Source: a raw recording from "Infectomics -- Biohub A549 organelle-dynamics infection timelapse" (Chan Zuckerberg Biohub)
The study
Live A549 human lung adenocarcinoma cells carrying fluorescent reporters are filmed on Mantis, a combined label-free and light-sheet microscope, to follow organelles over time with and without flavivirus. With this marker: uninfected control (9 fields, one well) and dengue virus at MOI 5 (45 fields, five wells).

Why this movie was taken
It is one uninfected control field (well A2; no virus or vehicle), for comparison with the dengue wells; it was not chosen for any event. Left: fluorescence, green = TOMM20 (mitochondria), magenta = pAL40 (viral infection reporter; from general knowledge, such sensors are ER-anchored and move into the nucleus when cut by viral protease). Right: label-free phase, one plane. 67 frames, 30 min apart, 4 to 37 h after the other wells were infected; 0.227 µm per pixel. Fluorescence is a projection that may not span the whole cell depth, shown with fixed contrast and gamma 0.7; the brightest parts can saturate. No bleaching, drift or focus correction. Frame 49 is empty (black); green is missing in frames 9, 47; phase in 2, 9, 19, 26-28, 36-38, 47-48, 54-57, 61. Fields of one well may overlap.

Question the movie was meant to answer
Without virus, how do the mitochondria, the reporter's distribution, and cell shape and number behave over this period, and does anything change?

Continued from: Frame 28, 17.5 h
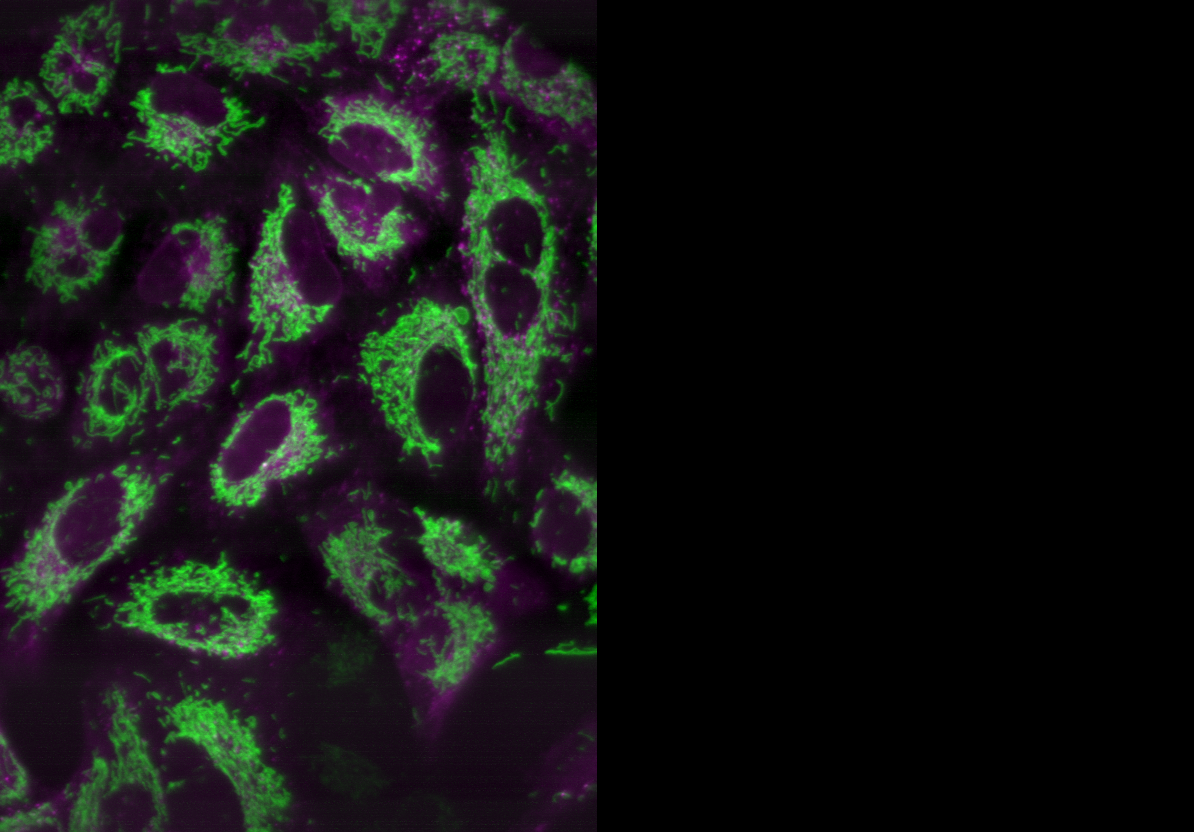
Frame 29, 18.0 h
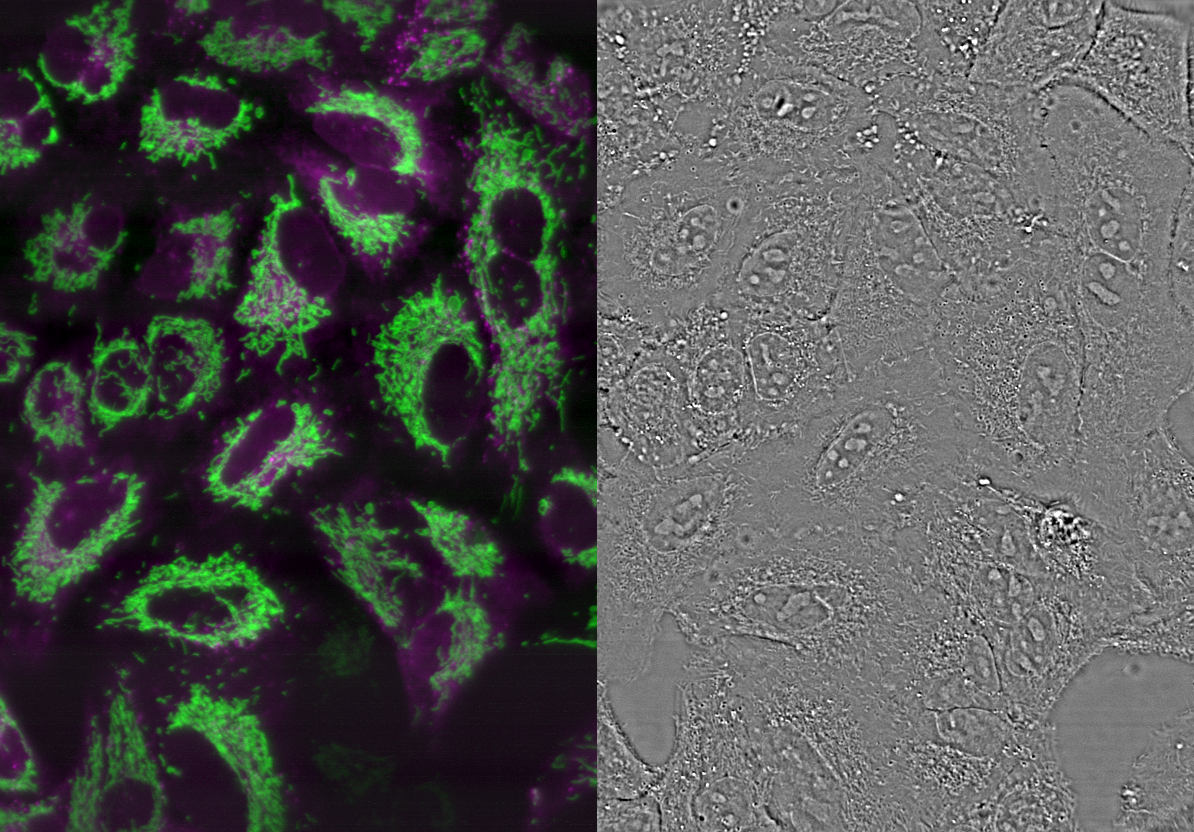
The left-edge cell that had contracted at 17.5 h has divided. Its compact cluster of mitochondrial fragments is now two separate bodies, and the lower daughter already has mitochondria around a nuclear space. Phase shows that daughter still granular and sharply bordered, as expected before it has fully respread. Mitochondrial partitioning and separation into two bodies therefore took about 30 min, matching the earlier divisions. The cell at the top right margin, whose large nucleus showed nucleoli at 16.0 h, now has sharp borders, granular contents and no clear nucleus, so it is probably entering mitosis.

The upper-left daughters are further along, having spread and gathered tubular mitochondria into arcs beside their nuclei. In the tailed cell's daughters, phase now resolves nuclear outlines with small nucleoli, consistent with rRNA synthesis restarting about 1.5 h after they separated.

The tall cell at right encloses two nucleolus-bearing nuclear lobes in what looks like one shared mitochondrial network. It is probably binucleate or deeply lobed, although two closely apposed cells remain possible.

In the flattened cell's daughters, nuclear pAL40 is only about half the cytoplasmic level, so there is no nuclear accumulation here or across the population.

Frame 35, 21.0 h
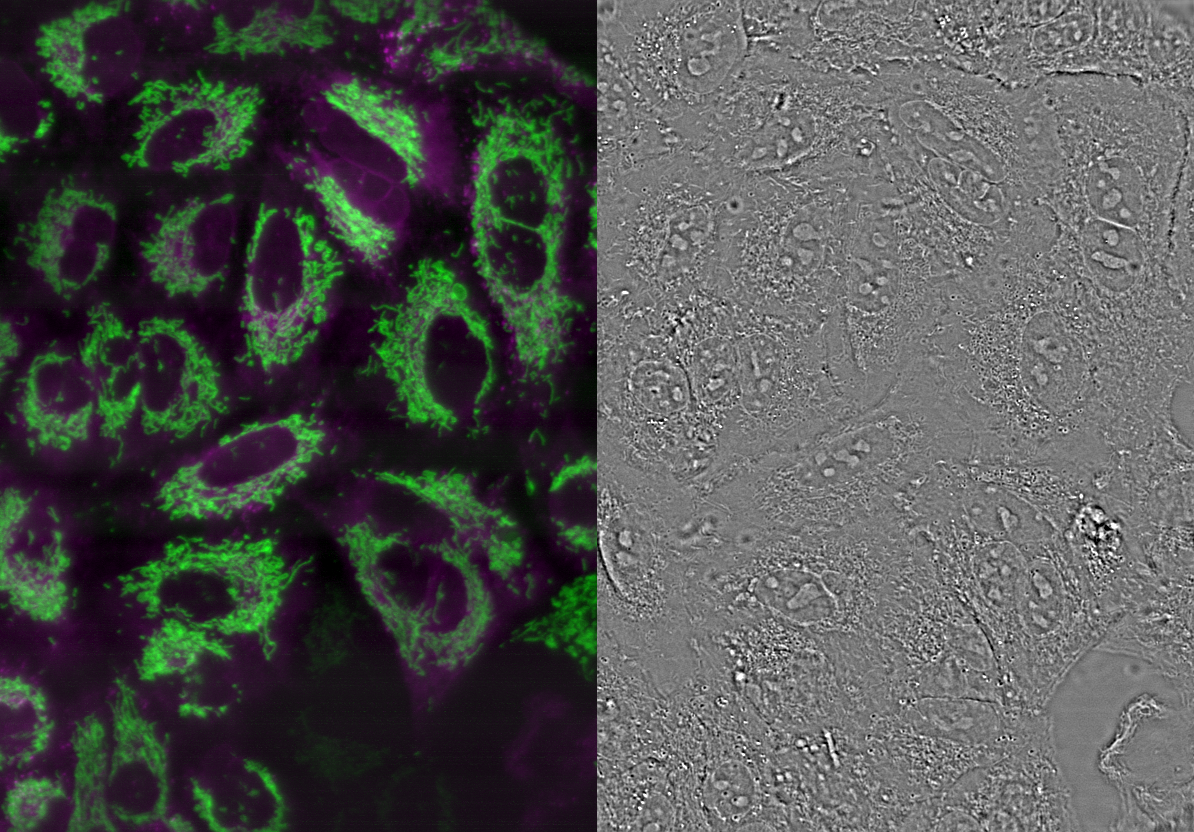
Uninfected A549 cells are still dividing and filling open substrate. The top right cell that was losing its nuclear outline at 18.0 h became two rounded bodies with separate mitochondria at 18.5 h and respread by 19.5 h. The lower cell with the broad mitochondrial arc kept its network until 19.0 h, was smooth and rounded at 19.5 h, with mitochondria broken into short, dispersed pieces, and formed two daughters by 20.0 h. By 21.0 h these are respreading, the upper with dense clustered mitochondria and the lower with a sparser arc. The lower-left gap has closed, probably through spreading of its border cells. At the remaining gap, a cell edge has abruptly become thick and ruffled, consistent with retraction or active ruffling; its cause is unclear.

In the tall right-hand cell, mitochondria line the cleft between two nuclei, as they have since about 5 h, favouring binucleation, though apposed cells remain possible.

The flattened cell's daughter nuclei stay dimmer in pAL40 than their bright cytoplasm. From about 19.0 h bright branching lines cross them where nuclear lobes meet, as expected of ER-linked envelope around irregular nuclei.

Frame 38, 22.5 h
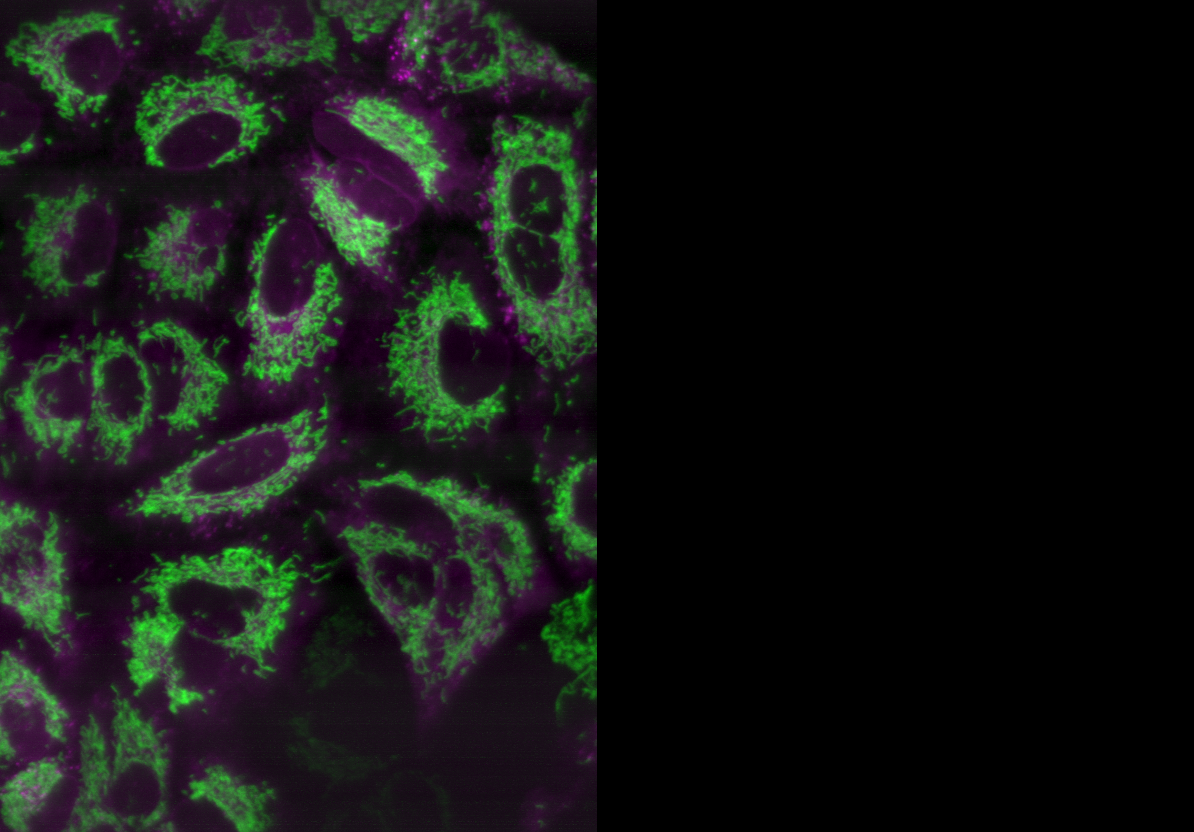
The population spends this interval in interphase. No cell shows the compaction and fragmented mitochondria of earlier divisions, although cell borders cannot be checked without phase.

Mitochondria keep repositioning. In the cell beside the tall right-hand one, the thin strand closing the ring around the nucleus breaks up by 22.0 h and is gone by 22.5 h, leaving a crescent. Microtubule-based transport toward one side, or nuclear movement, could do this; the network stays tubular, so stress-induced fragmentation is unlikely. In the left-hand trio, the middle cell's irregular mitochondria settle into an oval around its nucleus.

The tall cell keeps a mitochondrial strand across its nuclear cleft, now branched, further supporting binucleation. The lower right wedge-shaped cell also encloses two nuclear spaces, so it may be binucleate too.

About 5.5 h after division, pAL40 in the flattened cell's daughter nuclei is roughly 0.4 to 0.6 of the surrounding cytoplasm, within the range of their neighbours; they look brighter only because the lineage carries more reporter. The sharp line between them is probably nuclear-envelope reporter, since the envelope is continuous with ER.

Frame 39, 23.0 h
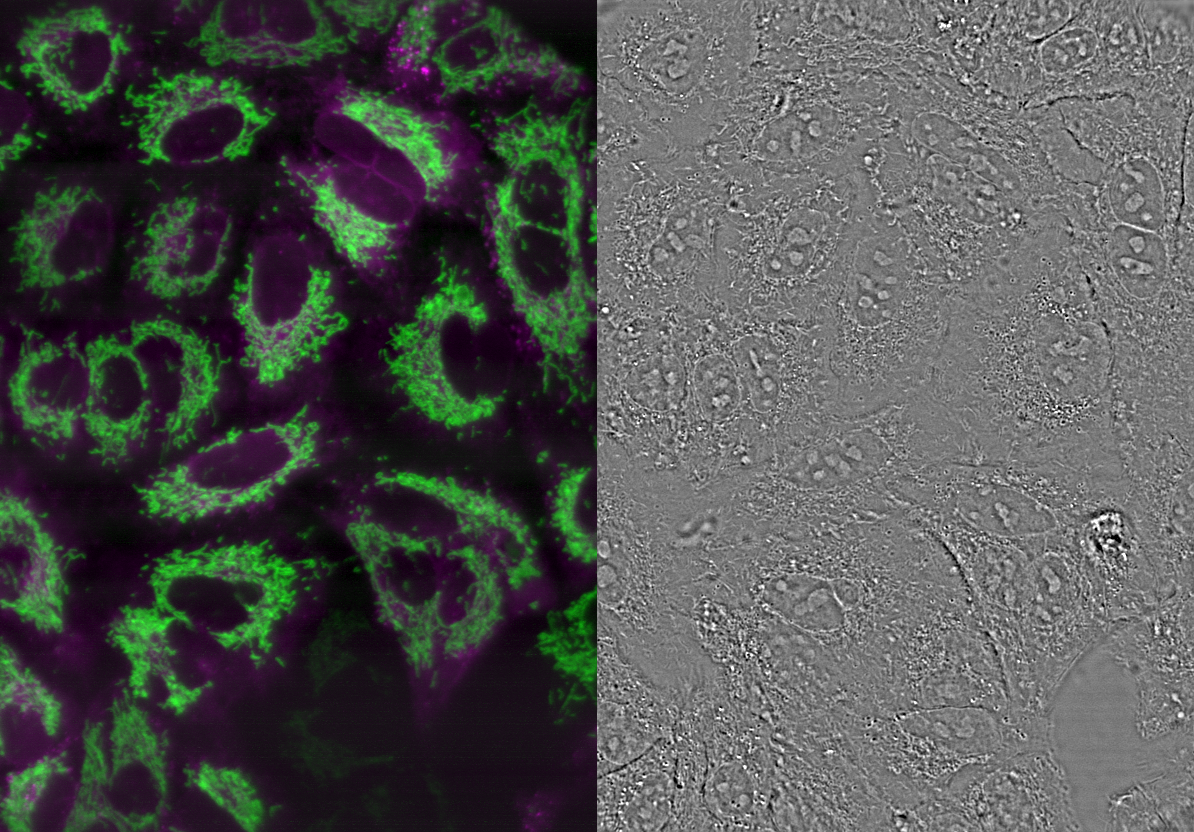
The population is still in interphase, and with phase back the cells' borders can be checked: they are spread, with smooth nuclei and prominent nucleoli, and none is rounded. That confirms the mitotic lull inferred at 22.5 h.

Mitochondrial repositioning continues. In the central cell, the arm along one side of the nucleus has withdrawn, leaving a cup around the lower pole with curled, looped tubules. The weaker expresser to its left has done the reverse, its irregular patch opening into a partial ring around the nucleus. Opposite changes in neighbours favour local transport or nuclear movement over a shared stress.

Phase shows two nucleolus-bearing nuclei in both the tall right-hand cell and the wedge-shaped cell, strengthening binucleation, although apposed cells are not excluded.

The branched pAL40 line between the flattened cell's daughter nuclei, present since about 19 h, persists as rims around nuclear lobes, probably folded nuclear envelope or ER between them. The nuclei themselves remain dimmer than their cytoplasm.

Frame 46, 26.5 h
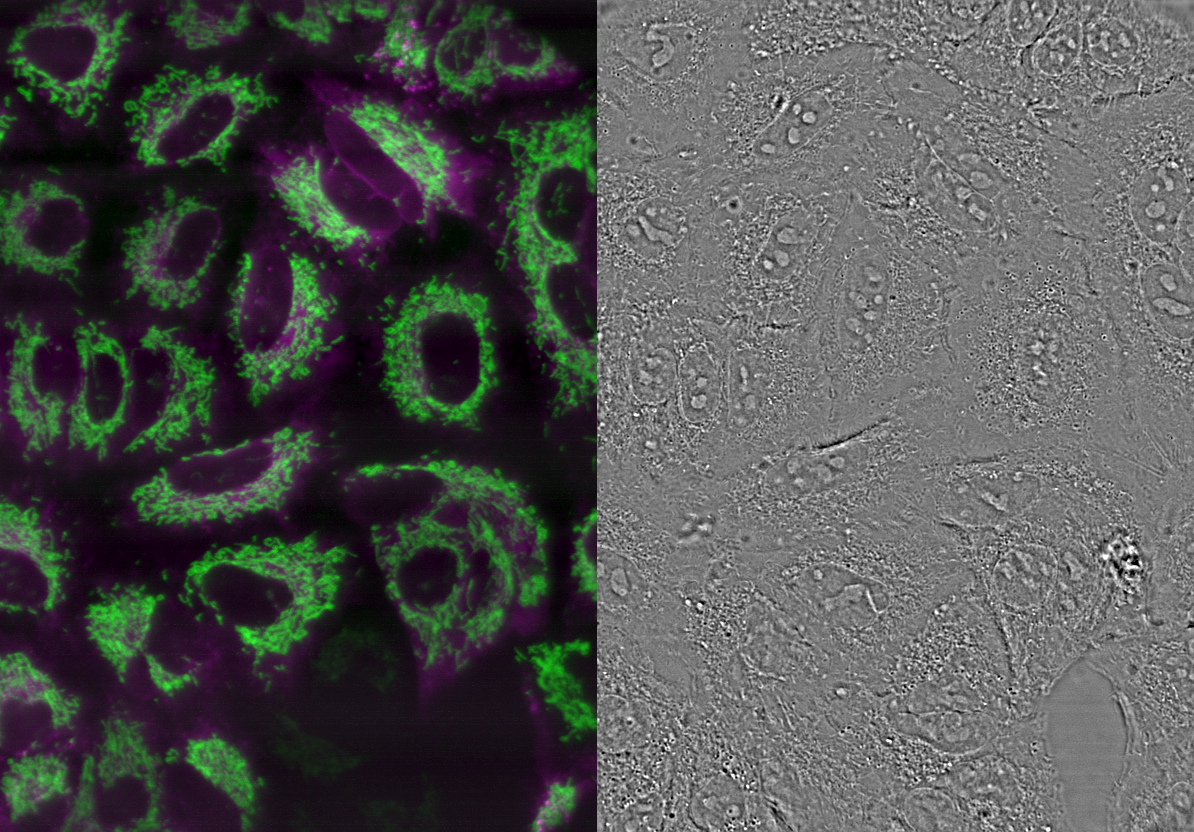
The lull in mitosis has probably ended, with likely divisions at the field margins. The cell beside the remaining gap was compact, sharply bordered and tethered by retraction fibres at 24.0 h and flat again by 25.0 h. A top-edge cell retracted at 25.0 to 25.5 h and left two TOMM20 patches by 26.0 h; a neighbour on that edge had rounded at 24.5 h. The field edge cuts off all these outcomes.

In the crescent cell, mitochondria have re-enclosed the nucleus. The cup stayed open until 25.0 h, its arms advanced by 26.0 h and the ring closed by 26.5 h, so the 22.5 h asymmetry was reversible. Transport or nuclear recentring fits. Its nucleoli now look smaller and more broken up; prophase is possible, as is a different plane, and it has not rounded.

The tall cell's nuclei have moved apart, with a broad mitochondrial bridge between them, which makes two apposed cells harder to exclude. The flattened cell's daughter nuclei keep pAL40 rims but stay dimmer than their cytoplasm about 9.5 h after division, without a population-wide nuclear rise.

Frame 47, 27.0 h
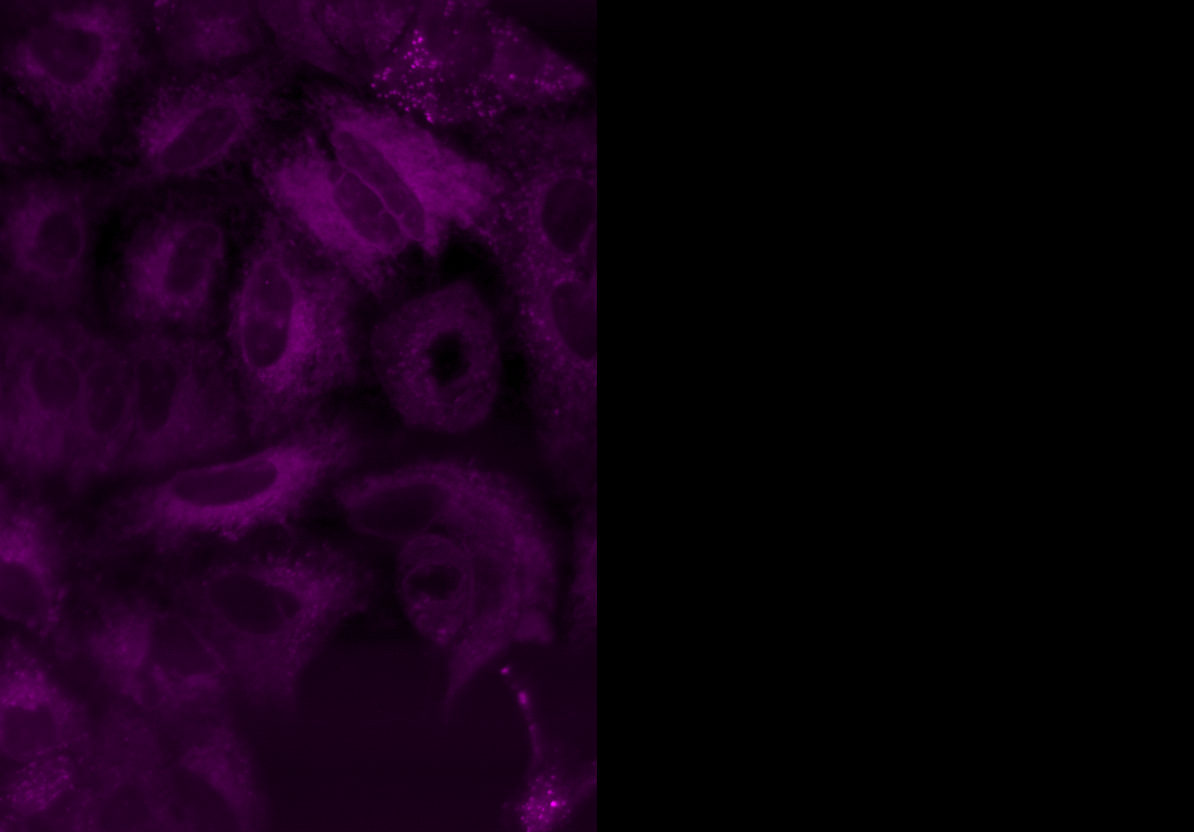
The ring cell whose nucleoli were breaking up at 26.5 h has probably entered mitosis. pAL40 now outlines a compact, rounded cell body and surrounds a dark centre that is smaller and more ragged than the former oval nucleus. Nuclear-envelope breakdown would explain this, with reporter entering the old nuclear space and condensed chromosomes excluding it. Prophase therefore now looks the better reading of the 26.5 h nucleoli, although phase and TOMM20 are missing and mitochondrial fission cannot be checked.

In the wedge-shaped cell, one nuclear region has become a round, sharply outlined body with a similarly shrunken, irregular centre, while the cytoplasm beside it stays spread. This may be a second mitotic entry, which would argue for apposed cells rather than one binucleate cell.

pAL40 traces thin rims around several other nuclei, consistent with ER-linked envelope. The flattened cell's daughters keep their rims and branched line, and without TOMM20 overlaid their lobed nuclei are plainly dimmer than the bright cytoplasm, so this is not nuclear accumulation.

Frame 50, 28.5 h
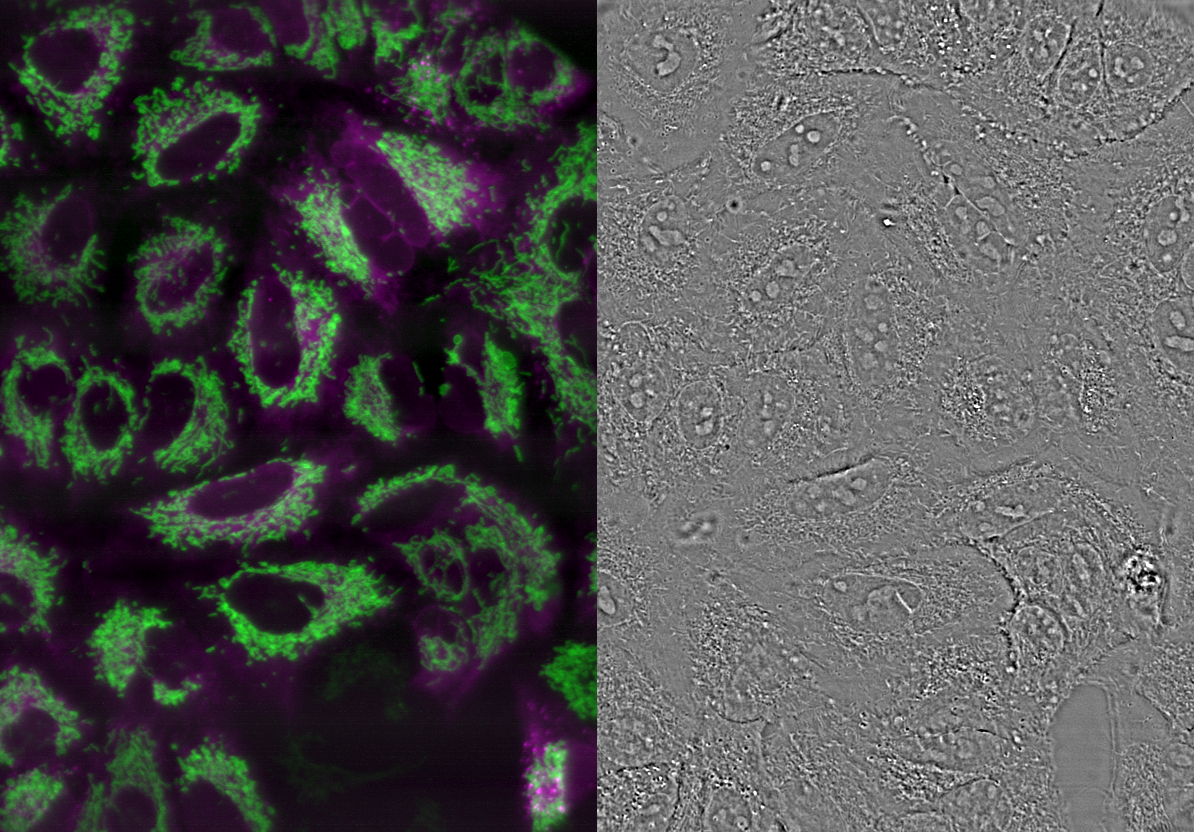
The ring cell has completed mitosis, confirming the entry inferred at 27.0 h. At 27.5 h TOMM20 marked short mitochondria scattered through its compact body around a small clearing; by 28.5 h two flattening daughters each hold denser, partly tubular mitochondria on the side away from their sister. Centrosomes left at the former spindle poles may be gathering them there. Nucleolus-like bodies have returned in phase, and pAL40 shows no clear enrichment in the new nuclei.

The round body in the wedge-shaped cell has probably divided too. Its dim mitochondria at 27.5 h have become two small networks, each around a clear space, while the adjoining crescent kept long tubules throughout. Nuclei sharing cytoplasm generally enter mitosis together, so my earlier binucleate reading was probably wrong and these were apposed or overlapping cells.

The flattened cell's daughter nuclei keep the branched pAL40 line about 11.5 h after division, with nuclear signal near 0.4 of the cytoplasm, no higher in proportion than in other cells.

